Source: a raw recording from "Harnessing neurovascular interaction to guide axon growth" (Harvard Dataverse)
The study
The authors grow microvessels from human brain endothelial cells (hCMEC/D3, unlabelled) and GFP-labelled human brain pericytes in collagen/hyaluronan gels, and ask whether aligned vessels can direct axons. This assay tests vessel barrier function; no neurons or axons are described in it.

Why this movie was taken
It is one of several stage positions in a set recorded with or without thrombin; fields from one device may overlap, and a field need not contain a lumen. By file name: high-hyaluronan gel, grown under flow, day 5, perfused at 1 µL/min with 10 U/mL thrombin. 4-kDa FITC-dextran, mixed with the thrombin per the paper, is perfused through the gel outside the vessels. Grey is 488 nm fluorescence: GFP pericytes (bright cells) and dextran (diffuse) share one channel; cells or lumens that exclude dye look dark. Single confocal plane, 1.66 µm/pixel, 59 frames 60 s apart (0 to 58 min); perfusion onset unrecorded. Smoothed, shrunk, fixed contrast, gamma 0.7; not registered, so drift can move cells or take them out of plane. The view changes abruptly at frame 50 (inferred sample or focus shift). The detector saturates in up to 75% of the field.

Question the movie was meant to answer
Where and when does dextran fluorescence change in the gel during perfusion with thrombin, and does it enter or stay out of any vessel lumens or cells?

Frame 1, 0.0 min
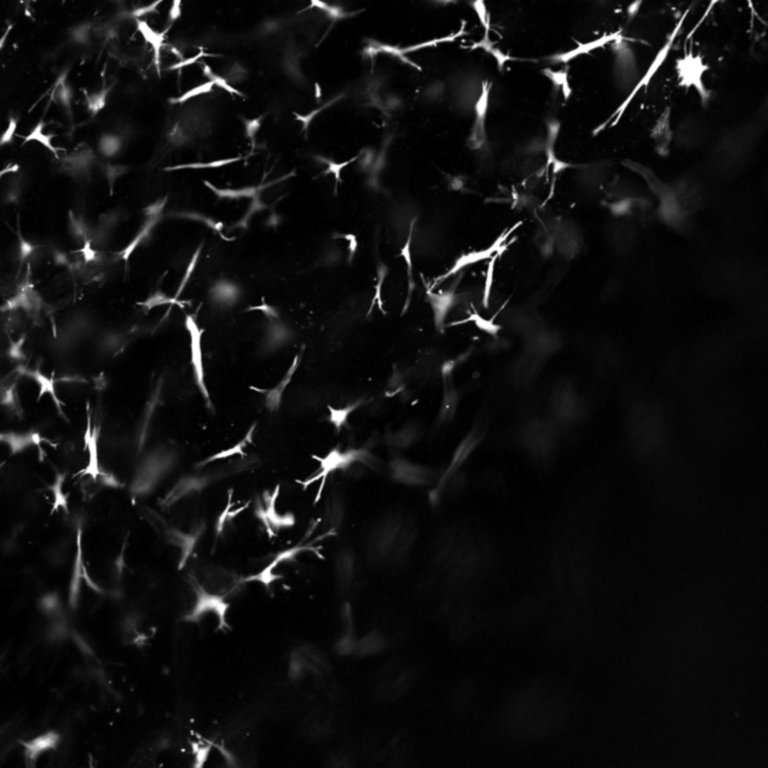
Human brain pericytes are spread through a collagen/hyaluronan gel shared with unlabelled brain endothelial cells, which at day 5 may have formed vessels. Endothelial cells seal a vessel with tight and adherens junctions, and pericytes normally support that seal. In other endothelia, thrombin cleaves PAR1 and drives Rho-dependent actomyosin contraction, which pulls junctions apart within minutes. Here 4-kDa FITC-dextran, small enough to pass through modest gaps, arrives with thrombin from the gel side, so a leaky vessel would let dye inward and a tight one would stay dark against a filled matrix.

At this moment the gel holds little or no detectable dextran: the spaces between cells are nearly black, so almost all signal is pericyte GFP. The pericytes are spindle-shaped or star-shaped with branching processes, as expected of cells that have attached to and pulled on a 3D matrix; a few compact ones are less spread, and blurred ones lie above or below the plane. In-focus pericytes thin out toward the lower right, perhaps because the gel has fewer cells there, ends, or tilts out of plane. No lumen can be identified yet, because an empty vessel and dye-free gel look equally dark. Whether thrombin has already reached these cells is unknown.

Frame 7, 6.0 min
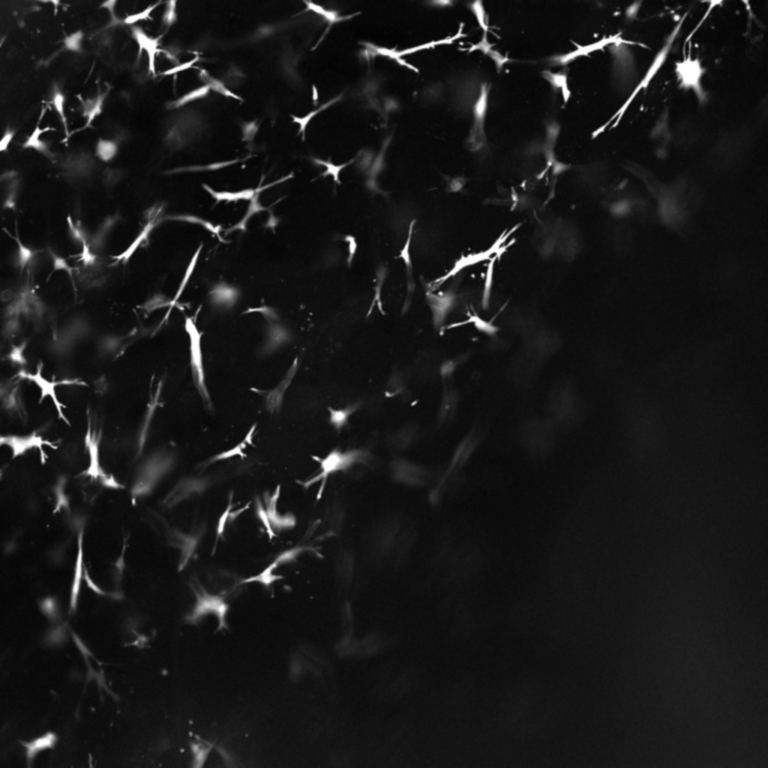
Dextran is probably beginning to reach this part of the gel, but only as a trace. A faint haze appears almost entirely between 1 and 2 minutes, strongest toward the far lower-right edge, and then barely rises to 6 min. The spaces among the pericytes brighten too, more weakly, and the upper-left corner rises again at 5 to 6 min, so the dye probably has more than one way in. Neighbouring fields of the same set gain a haze in the same minute, as expected if a little perfusate leaked in ahead of the main flow, although fluorescence from out-of-focus dye could contribute. The haze meets no sharp boundary and outlines no dark tube, so it does not yet test any vessel wall.

The pericytes keep their branched shapes, with no clear retraction. On the left, several sharpen as neighbours blur, and they shift slightly together, so the gel is probably moving through the focal plane, perhaps under perfusion pressure, rather than each cell crawling. A slow, thrombin-driven pull on the matrix by the cells could also contribute, but this movie cannot separate the two.

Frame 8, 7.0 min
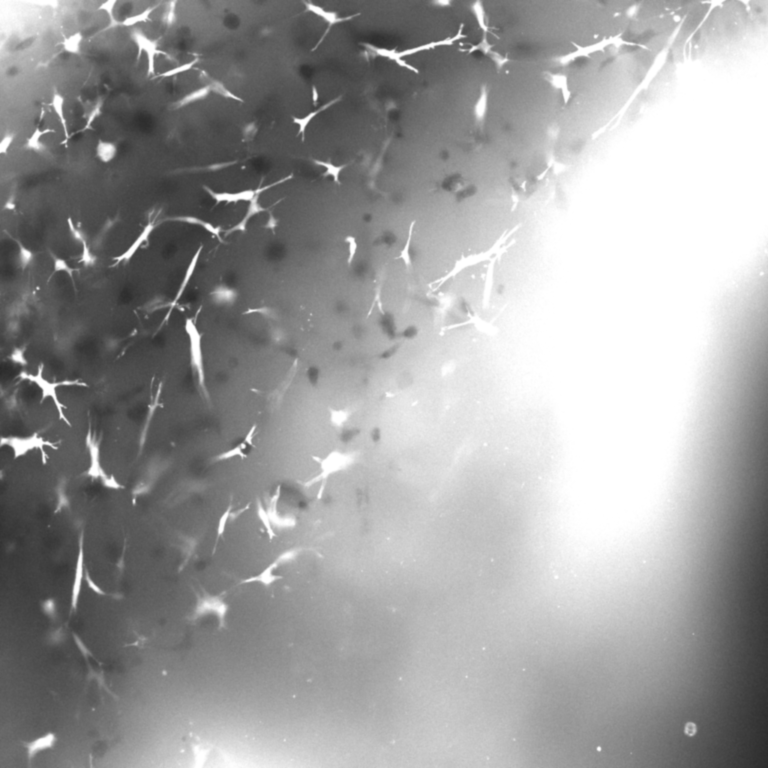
Dextran floods the gel within this one-minute interval, which marks the main arrival of the perfusate and presumably of the thrombin mixed into it. A 4-kDa dextran diffuses only about 0.13 to 0.19 mm in a minute at its rate in water (about 150 µm²/s; PMC3821608), so filling a field about 1.3 mm wide probably needs bulk flow. The dye is densest in a broad band within the pericyte-poor region, alongside the cell-bearing gel, and also bright at the upper-left corner and lower edge, while the far right edge is darker. Neighbouring fields flood in the same minute, mainly in cell-free space beside the gel. Dye probably enters along several paths, some perhaps from outside the plane.

The dye-filled surroundings now reveal small, dark, rounded or irregular bodies among the pericytes. These exclude dye and are probably unlabelled endothelial cells with intact membranes, though small enclosed spaces are possible. No continuous tube is evident, and saturation would hide one in the band. The pericytes keep their shapes and positions, so no contraction is visible yet.

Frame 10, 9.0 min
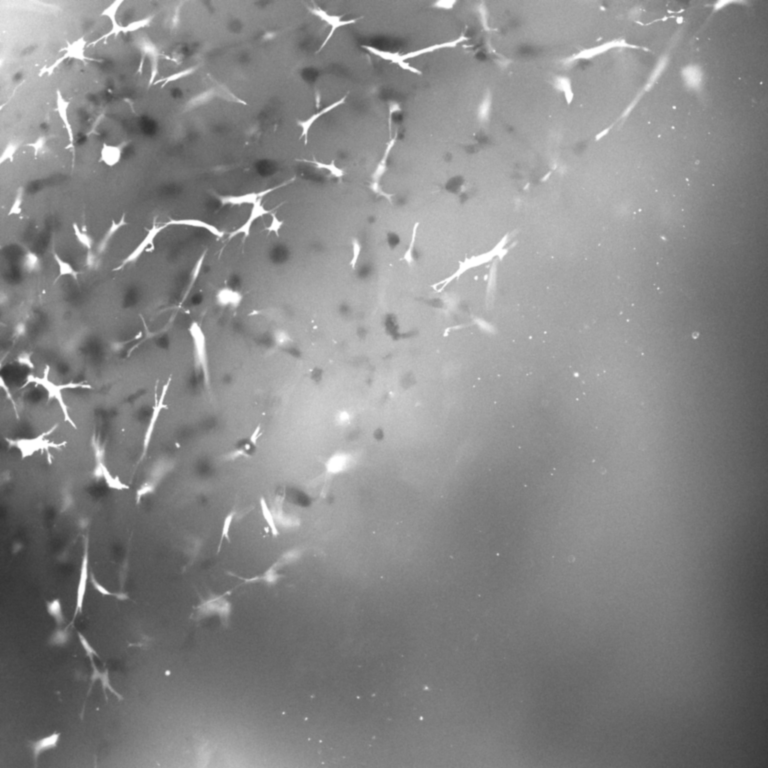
The dense dextran band loses its saturation within about a minute, by 8 min, and fades by roughly another quarter by 9 min, while the matrix among the pericytes brightens by about two-thirds. A band this wide vanishing so fast is more than diffusion should manage, so the pulse was probably carried off or mixed by flow. Fine specks in the pericyte-poor region take up a new pattern in each frame, as particles suspended in liquid would. This suggests that region is a fluid channel or layer beside or over the gel. The gel filling as the fluid empties fits dye soaking more slowly into the matrix.

Within the cell-bearing gel, dye now surrounds the unlabelled bodies, and they stay dark. Several lie directly against pericytes, as endothelial cells might, but none joins into a continuous tube, so a lumen barrier still cannot be judged. The pericytes keep their branches; some sharpen while others blur, and the group shifts slightly together, which fits gel movement through focus better than thrombin-driven retraction.

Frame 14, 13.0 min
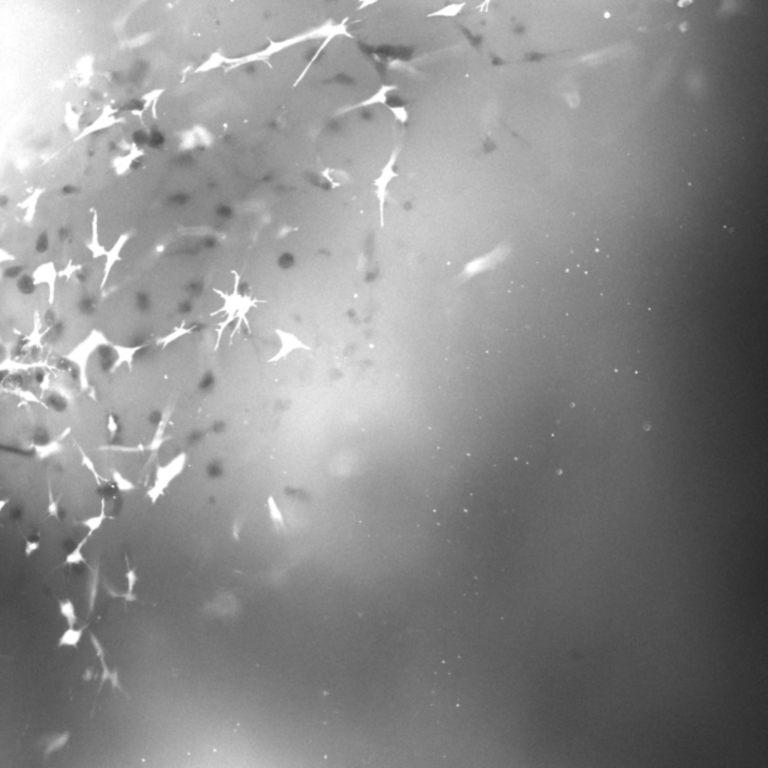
Dextran continues to load the cell-bearing gel, now mainly from the upper-left corner, where brightness builds minute by minute until the signal saturates. The matrix among the pericytes brightens more modestly, while the far right edge dims, most clearly after 12 min. Dye is probably being carried or diffusing inward from a concentrated supply beyond that corner, although a changing focal depth could alter brightness too.

The unlabelled cells still exclude dye as their surroundings brighten, so their membranes probably remain intact. Near the top, some are elongated and joined by thin dark strands, and a narrow dark line enters at the left edge. These could be endothelial processes or short cords, but no dye-free lumen can be confirmed.

The pericytes are not sprouting: a compact bright cell resolves into a many-armed star while the arched cell nearby fades, as expected if the gel is steadily moving through focus. No thrombin-driven retraction is evident.

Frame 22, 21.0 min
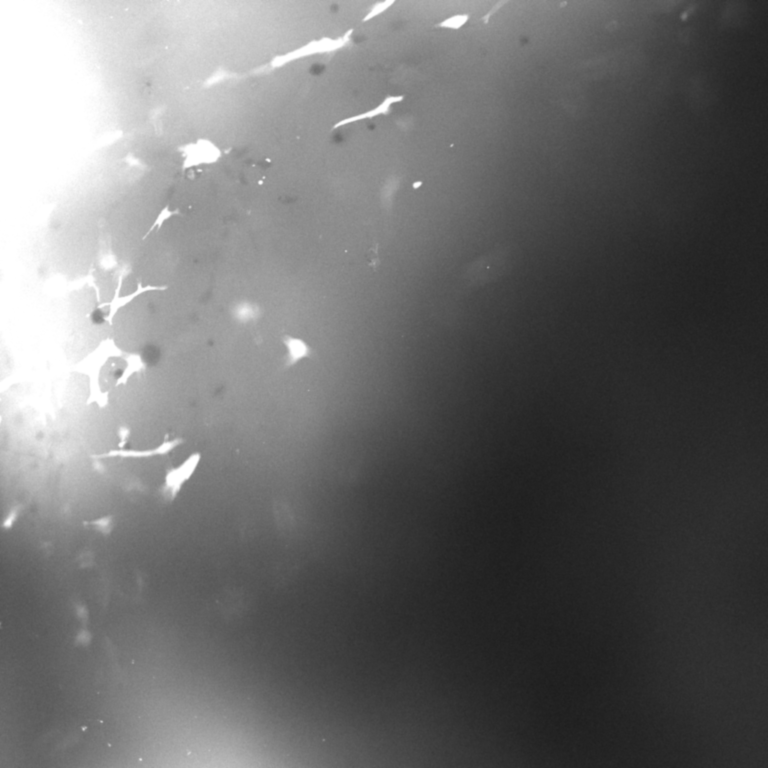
Dextran is becoming concentrated on one side of the gel. The saturated region spreads from the upper-left corner down the left edge, while dye dims across the pericyte-poor side, fastest between 14 and 17 min. The gel's inner edge follows: after brightening until 15 min, it loses more than half its signal by 20 min, and the matrix farther in dims by about a quarter. The drifting specks vanish by about 19 min. Dye-bearing fluid is probably leaving that side and dye washing out of the nearest gel, and neighbouring fields also lose dye from cell-free space in the same minutes. Movement of the focal plane could add to this. The growing brightness at upper left fits continued supply from that side.

Many unlabelled cells fade from view, but this does not show dye entering them: some probably leave focus and others are lost in glare. Those still distinct, beside the forked pericyte and in the crook of a second, lower arched pericyte, stay dark. No lumen appears.

The many-armed pericyte rounds into a blur by 17 min, which could resemble thrombin-driven retraction. Yet a nearby spindle-shaped pericyte sharpens and the forked one shows longer branches over the same period, so movement through focus remains likelier, without excluding some contraction.

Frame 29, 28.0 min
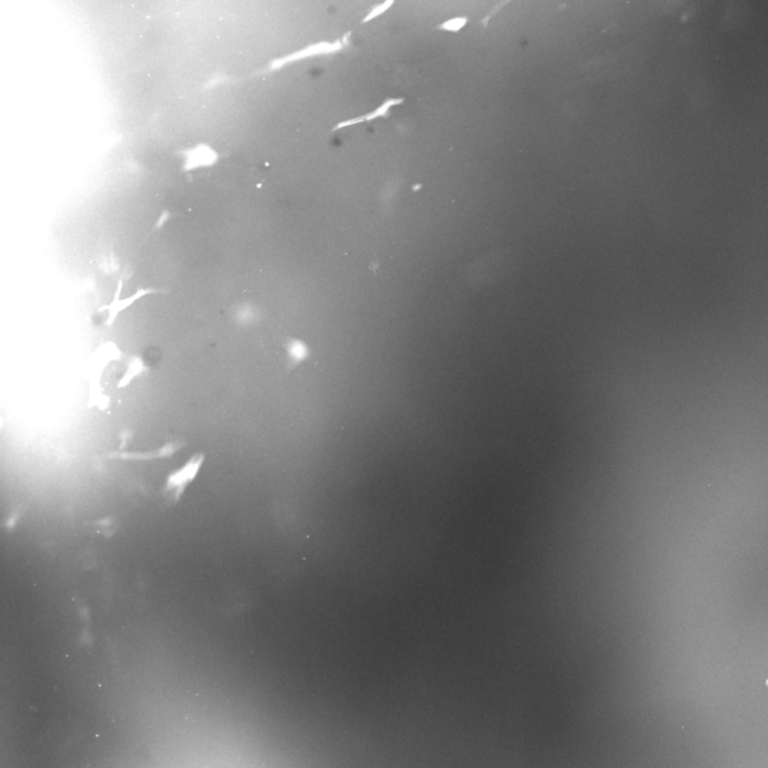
Dextran is returning to the pericyte-poor side after its earlier dimming, so delivery there is uneven over time. Brightness rises slowly to about 23 min, then faster, building a broad glow near the right edge while the darker zone between it and the cell-bearing gel also lifts. A second dye-bearing stream or layer probably lies there, although fluorescence from another depth could contribute. From about 26 min a dim notch appears within the glow at that edge; its blurred outline and incomplete view do not establish a vessel lumen.

The dark body beside the arched pericyte becomes a ring with a paler centre. Dye entry through a damaged membrane could do this, but defocus is likelier, because neighbouring pericytes blur too. An unlabelled body beside the upper spindle-shaped pericyte still excludes dye. The forked and lower pericytes lose fine branches from view without clearly drawing inward, so thrombin-driven retraction remains unproven.

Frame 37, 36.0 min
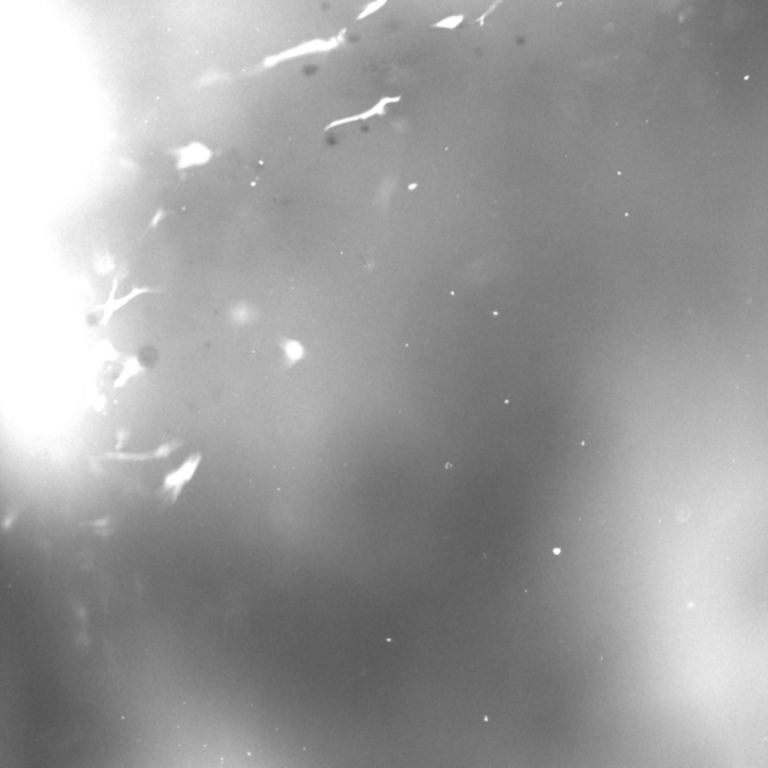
Dextran keeps loading the pericyte-poor side, and particles are again being carried through it. The glow near the right edge strengthens steadily, with the largest gains by about 33 min, and the darker zone between it and the cell-bearing gel also lifts. At 31 to 32 min a brief pulse also reaches the gel: the matrix and the lower edge brighten within a minute, then largely fall back by 34 to 35 min. Neighbouring fields brighten briefly at the same time. One speck appears at 29 min and many from 31 min, rearranged in every frame, so a short burst of flow probably delivered both dye and particles, which may be dye aggregates or cell debris. A shift in focal depth could add to the slower changes. The dim notch stays darker than the glow but brightens with it, so it is not shown to be a sealed lumen.

The supply at upper left looks steady, but saturation would hide further loading. The unlabelled bodies beside the upper spindle-shaped pericyte remain dark after nearly half an hour in dye, so their membranes probably still hold. The pericytes drift slightly together and keep their branches and lengths, so no thrombin-driven retraction is evident.

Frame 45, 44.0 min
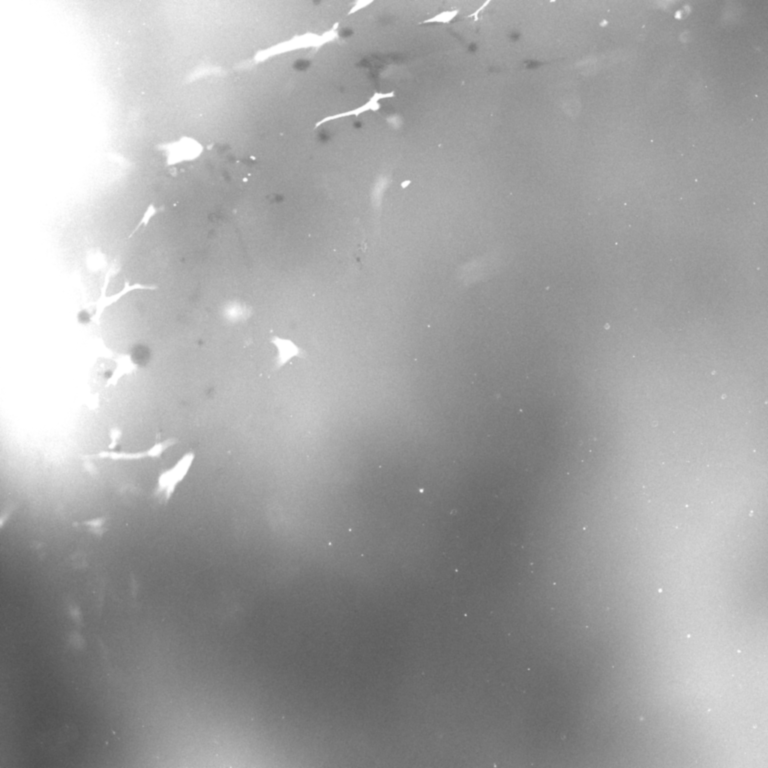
The unlabelled cells, probably endothelial, are still excluding dextran after more than half an hour in it. Beside the arched pericyte, the body that had become a pale-centred ring is uniformly dark again by 44 min. Dye that had leaked into a damaged cell would be unlikely to clear while its surroundings stay bright, so this strengthens defocus as the cause of the ring.

From about 37 min, more dark bodies emerge near the upper pericytes, including a branched one and others with thin processes. The central compact pericyte sharpens into a three-pointed star, and the whole group shifts together by about 15 µm. The gel is probably moving back through focus, with no sign of new sprouting or thrombin-driven retraction. The dark processes could belong to endothelial cords, but none encloses a visible lumen.

On the pericyte-poor side, the glow weakens modestly until about 41 min, then begins to recover, while its upper part brightens slightly throughout. Particles keep rearranging, and more of them appear from 42 min. Moving fluid is probably redistributing dye there, though depth change may contribute.

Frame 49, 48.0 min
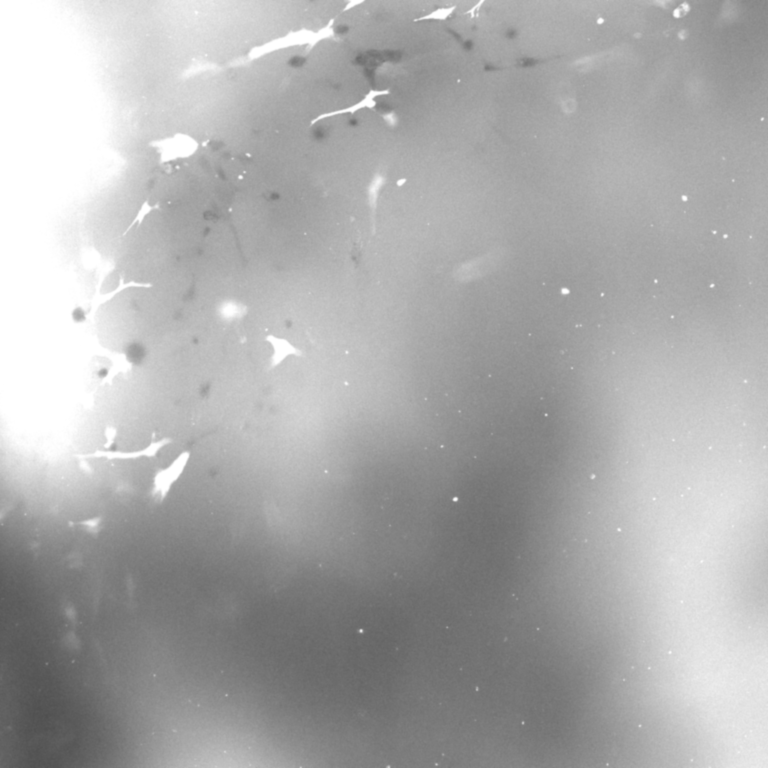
The unlabelled cells, probably endothelial, still exclude dextran, and their shapes are now clearer against the dye-filled gel. Near the upper pericytes, the branched dark cell becomes darker and more sharply outlined, and an elongated one shows thin processes extending from its body. Fainter dark bodies also emerge around the three-pointed pericyte. This happens gradually while the pericytes shift slightly together, so the gel is probably still moving through focus, revealing existing cells rather than growing new processes. The spread shapes suggest attachment to the matrix, and the dark interiors suggest intact membranes. Dye exclusion by single cells says nothing about junctions between them, though, and no tube or enclosed lumen is visible.

On the pericyte-poor side, the dextran glow strengthens again, steadily reversing its earlier modest weakening, while particles keep rearranging. Renewed dye delivery is likely, with depth change possibly contributing. The pericytes keep their branches, so thrombin-driven retraction is still not evident.

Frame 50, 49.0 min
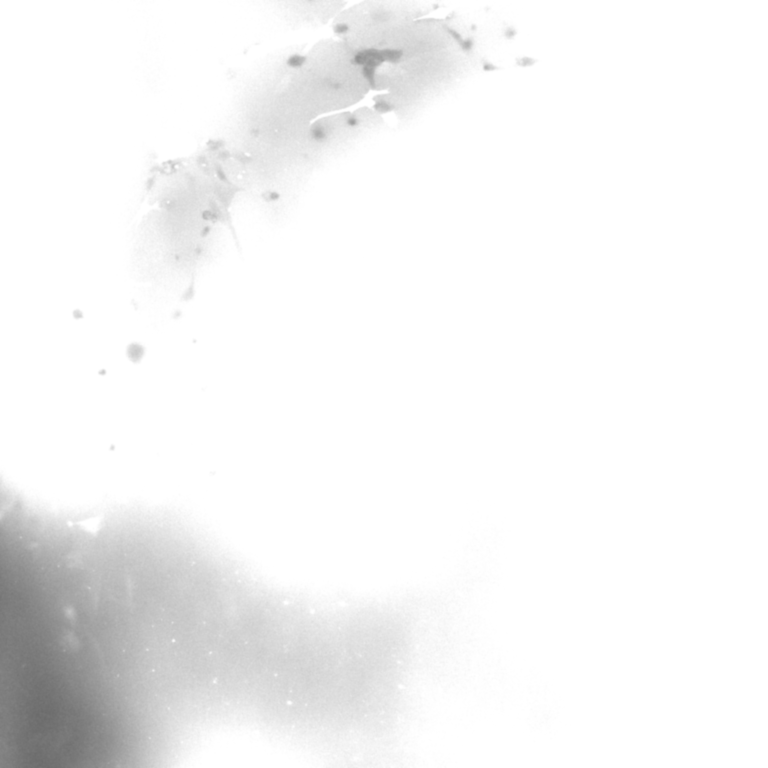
A second surge of dextran floods the field within one minute and saturates about three-quarters of it, probably bulk flow of concentrated perfusate like the 7-minute pulse. The still-visible cells keep their positions and outlines, so a focus shift is an unlikely main cause. A simple gain change is also unlikely, since the lower-left region brightens only modestly. Neighbouring fields flood in the same minute, mainly in cell-free space, while gel deeper in rises far less. In this field the pericyte-poor side, including its formerly darker zone, now saturates, while a strip of gel around the upper cells brightens less. Fluid probably takes up the surge more fully than the matrix. The strip has graded edges and holds pericytes and unlabelled cells, so it is not a lumen.

The unlabelled cells, including the branched one and the round bodies beside the arched pericyte, stay darker than the dye around them. Their interiors look paler, probably from dye above and below, though some uptake cannot be excluded. Many pericytes vanish into the glare rather than visibly retracting, so any thrombin response in them is now hidden.

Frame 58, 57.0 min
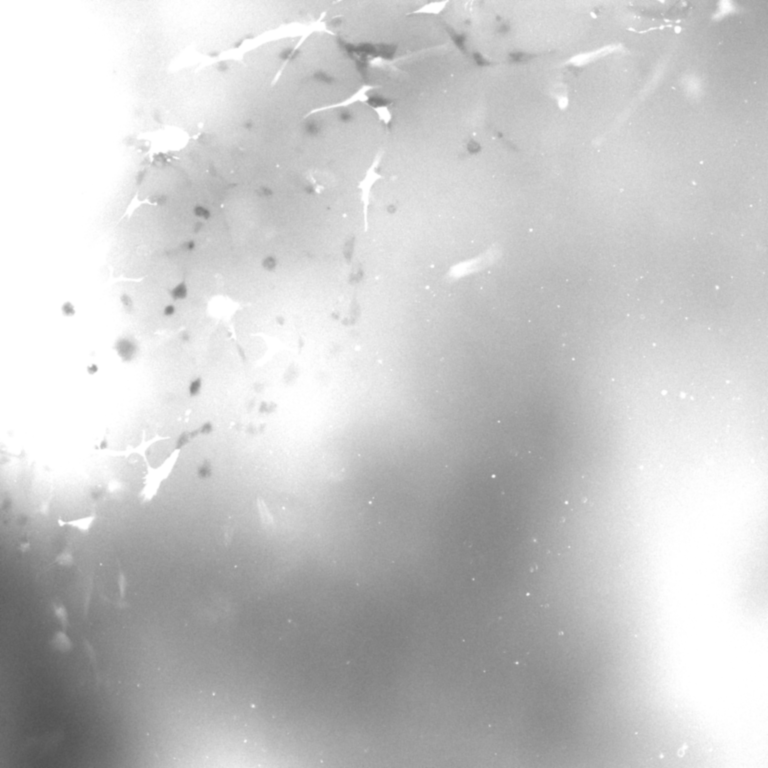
Dextran from the second surge is clearing at two speeds, fast from much of the fluid and slowly from the gel. Most of the pericyte-poor side loses its saturation within a minute, by 50 min, as particles keep rearranging there, so flow probably flushed it. The glow near the right edge stays saturated and shrinks only after about 54 min, so concentrated dye probably persists there. In the cell-bearing gel, the bright front retreats toward the left edge, where saturation persists. The matrix dims mostly between 50 and 55 min and then nearly levels off, still brighter than before the surge. Small dextran leaving a matrix mainly by diffusion would lag like this, and the remainder suggests dye is still being supplied.

The unlabelled cells emerge distinctly dark, including the branched one and bodies beside the arched pericyte, so their paleness at 49 min was probably glare, not lasting uptake. Near the top, elongated dark cells almost touch through thin processes, and fainter bodies line up below a spindle-shaped pericyte. These may be short endothelial cords, but none shows a lumen.

The pericytes re-emerge with long branches. The whole group keeps sliding slowly and smoothly through focus, with no jump at the surge and no sign of thrombin-driven retraction.

